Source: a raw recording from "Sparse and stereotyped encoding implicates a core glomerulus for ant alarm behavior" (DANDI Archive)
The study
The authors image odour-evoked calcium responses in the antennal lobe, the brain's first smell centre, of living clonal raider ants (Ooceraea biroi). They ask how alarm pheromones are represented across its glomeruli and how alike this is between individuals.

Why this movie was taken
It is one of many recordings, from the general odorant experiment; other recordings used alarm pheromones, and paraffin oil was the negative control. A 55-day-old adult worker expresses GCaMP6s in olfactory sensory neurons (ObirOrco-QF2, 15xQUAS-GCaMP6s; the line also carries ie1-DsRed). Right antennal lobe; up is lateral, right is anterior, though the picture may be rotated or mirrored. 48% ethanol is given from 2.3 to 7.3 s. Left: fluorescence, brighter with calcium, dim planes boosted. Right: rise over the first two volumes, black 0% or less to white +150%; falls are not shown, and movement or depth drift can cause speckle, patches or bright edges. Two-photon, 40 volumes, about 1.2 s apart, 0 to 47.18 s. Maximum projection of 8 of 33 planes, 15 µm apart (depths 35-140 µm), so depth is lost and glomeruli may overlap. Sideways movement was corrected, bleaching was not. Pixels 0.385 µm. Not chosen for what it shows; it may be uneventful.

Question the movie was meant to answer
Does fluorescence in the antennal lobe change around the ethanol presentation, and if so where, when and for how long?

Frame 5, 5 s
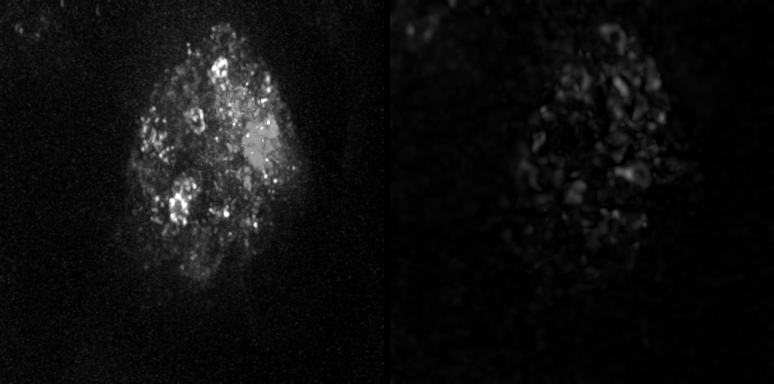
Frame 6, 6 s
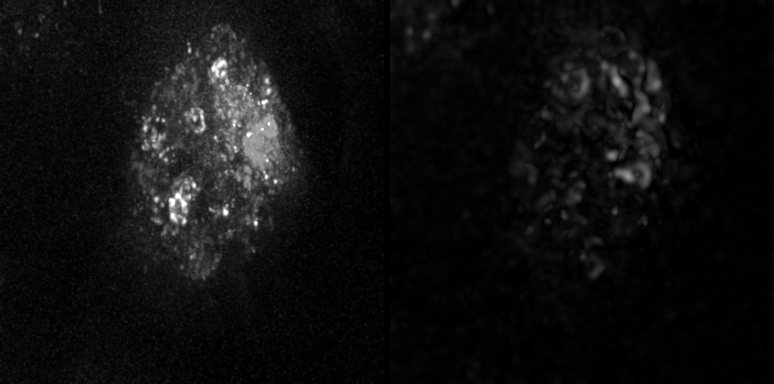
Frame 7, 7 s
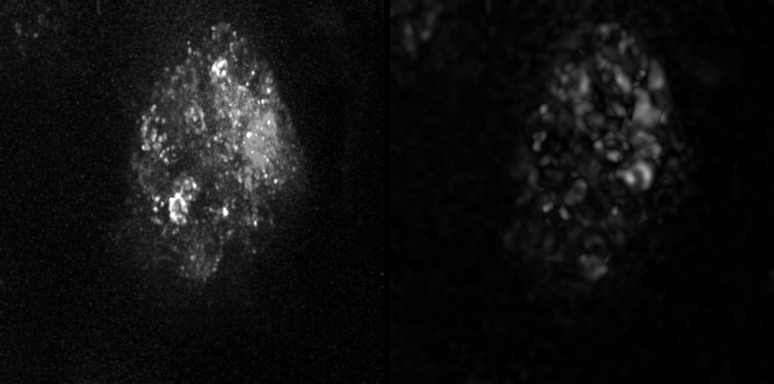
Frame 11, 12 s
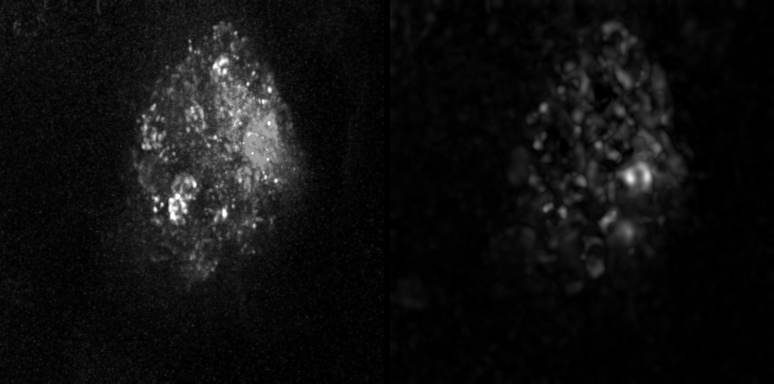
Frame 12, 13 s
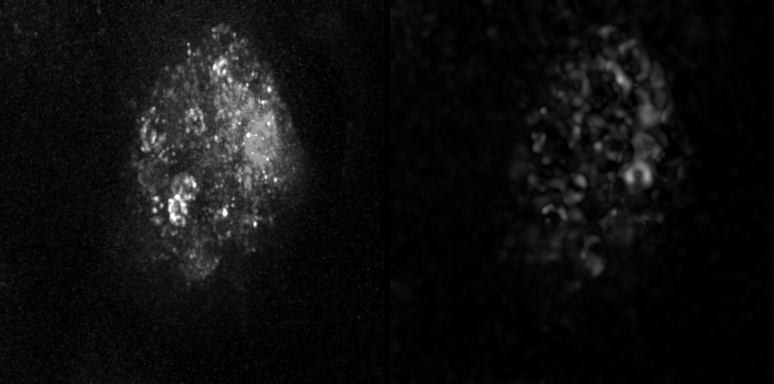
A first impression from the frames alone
One glomerulus carries the clearest odour-timed rise, while no strong broad activation occurs. Seen: the rise is faint at 4-5 s, grows in place through the pulse, is brightest around 8-12 s and fades gradually to about 14% by 30 s. It keeps its position through several apparent depth shifts. According to the notes, the same structure rises in this ant's repeat ethanol trial and in an isopropanol trial. Inference: a small set of sensory terminals responds to short alcohols, or to something common to all odour deliveries, such as airflow or humidity.

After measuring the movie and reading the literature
One ant smell-centre spot responds to ethanol
In one living ant, a horseshoe-shaped spot in the brain's first smell centre brightened when ethanol vapour arrived and faded over 10 to 20 seconds, in two ethanol trials and one isopropanol trial (3 of 3), but whether alcohol itself is the cause was not tested against a blank.

Sensory neurons in the ant's antenna end in small balls of nerve terminals, the glomeruli, and here those terminals carry a calcium indicator. The reader saw one horseshoe rise with ethanol and suspected a response to short alcohols, or to airflow or humidity.

Two tests are missing. No blank, paraffin-oil or unrelated odour from this ant was available, and I had projections rather than the 33 planes. The cause is therefore untested.

The rise itself is there in 3 of 3 trials of this ant: two ethanol, one isopropanol. In this movie ethanol is given from 2.3 to 7.3 s. The region reaches 27% at 4.8 s, 65-74% from 8 to 11 s and 82% at 12.1 s, and falls to half near 18 s. Raw fluorescence in the same pixels gains 21-33% and is back at its start by 30 s, so the late residue is largely display floor.

In the dF/F panel no other of 1,337 positions matches it in any of the three trials. In the raw projection it is not distinctive: 65 of 1,337 positions do as well or better here and 24 in the repeat, against none with isopropanol. 'Clearest' thus depends on computing dF/F plane by plane before projecting.

Could processing or drift have made it? The dF/F panel takes the largest rise over planes, hides falls, and uses a two-volume baseline whose volumes differ in depth, so it creates spurious bright patches. Components of the surrounding image account for 55-74% of the trace, although these contain neighbours' responses too. Against an artefact, the three trials align on the same horseshoe, with a common response of 76%; misaligned maps reach at most 46%. Sideways shift is at most 0.4 px. Drift would have to repeat its shape and timing three times.

'One glomerulus' is inferred. The arms share a time course in two of three trials, but a projection cannot rule out two units. An upper-left group and a posterior spot also respond weakly; the lobe mean only doubles, from 8 to 17%, so strong broad activation is absent.

Neither of two other ants confirms it. A delivery cue is made less likely, not excluded, by the group's published method: diverted air and a paraffin-oil check before each experiment.

The source paper could not be read. The nearest paper opened, PMC11265976, already reports that ethanol activates a countable set of glomeruli in this species. What remains is one place, in one ant, responding to two alcohols: ordinary sparse odour coding.

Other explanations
1. Depth drift or movement. For: real depth steps; surrounding-image components account for 55-74% of trace variance, although they also correlate with the stimulus time course and contain neighbours' responses; the raw projection is not distinctive in the two ethanol trials. Against: same shape and onset in 3 of 3 trials, sideways shift at most 0.4 px, similarity to frame 1 explains at most 12%. About 6%.
2. Airflow, humidity or solvent cue. For: all 3 trials share the delivery method; no blank seen. Against: in the follow-up study, said to use the same method, an existing air stream is redirected through a vial, and each ant was first given paraffin oil and confirmed constant. That this ant passed such a check is inferred. About 14%.
3. Broad tuning or line contamination: the response is odour-driven but not alcohol-specific. Both available odours are short alcohols at 48%, so selectivity cannot be judged. About 40%.
4. More than one glomerulus: the arms share a time course in 2 of 3 trials (r 0.95, 0.98); the third is 0.70, with one displaced frame. About 30%.

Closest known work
Nearest, PMC11265976 (opened): same species, line, method, odorants and 48% dose, ants of 15-20 and 60-61 days. Same: ethanol activates a countable set of glomeruli; isopropanol is often very broad in young but not old ants, which the local isopropanol map here at 55 days fits; ethanol activates none of six alarm-pheromone glomeruli, so this one is probably none of them (inference). Left as new: only that one particular place in one ant responds to both alcohols, with its time course; the text read does not describe it.
PMC2841603 (opened): Camponotus fellah projection neurons give reproducible odour-specific spots, mostly phasic-tonic with return to baseline over several seconds; shorter-chain primary alcohols and 2-octanol group together. Differs: species, cell type, 6-9-carbon odours.
PMC5960692 (opened): prolonged calcium in fly sensory axons outlasting the odour, with 1-butanol among the odours. Differs: species, odours.
PMC6581506 (abstract only): sustained calcium in fly sensory terminals.

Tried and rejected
Depth drift as sole cause: rejected on the 3-of-3 match. Late bright spots near (240,235) and (189,190): their rises do not follow the pulse and look like depth changes. Other ants: in rec_15990912 local correlation with frame 1 falls to 0.50-0.61 during the odour, so not counted; in rec_15998634 a ring near (253,195) reaches 77% at 4.8 s but the tissue is unstable and the fade irregular, so not counted; the pheromone spot near (245,213) reaches 80% while local correlation is 0.54-0.75. The +132% at frame 17 of the repeat is movement (local correlation 0.43). The first misalignment null (maximum 38%) let the lobe roll outside the mask; the replacement is stricter and its maximum is 46%. My suggestion that bright planes explain the weak raw-projection contrast is an inference, not shown.

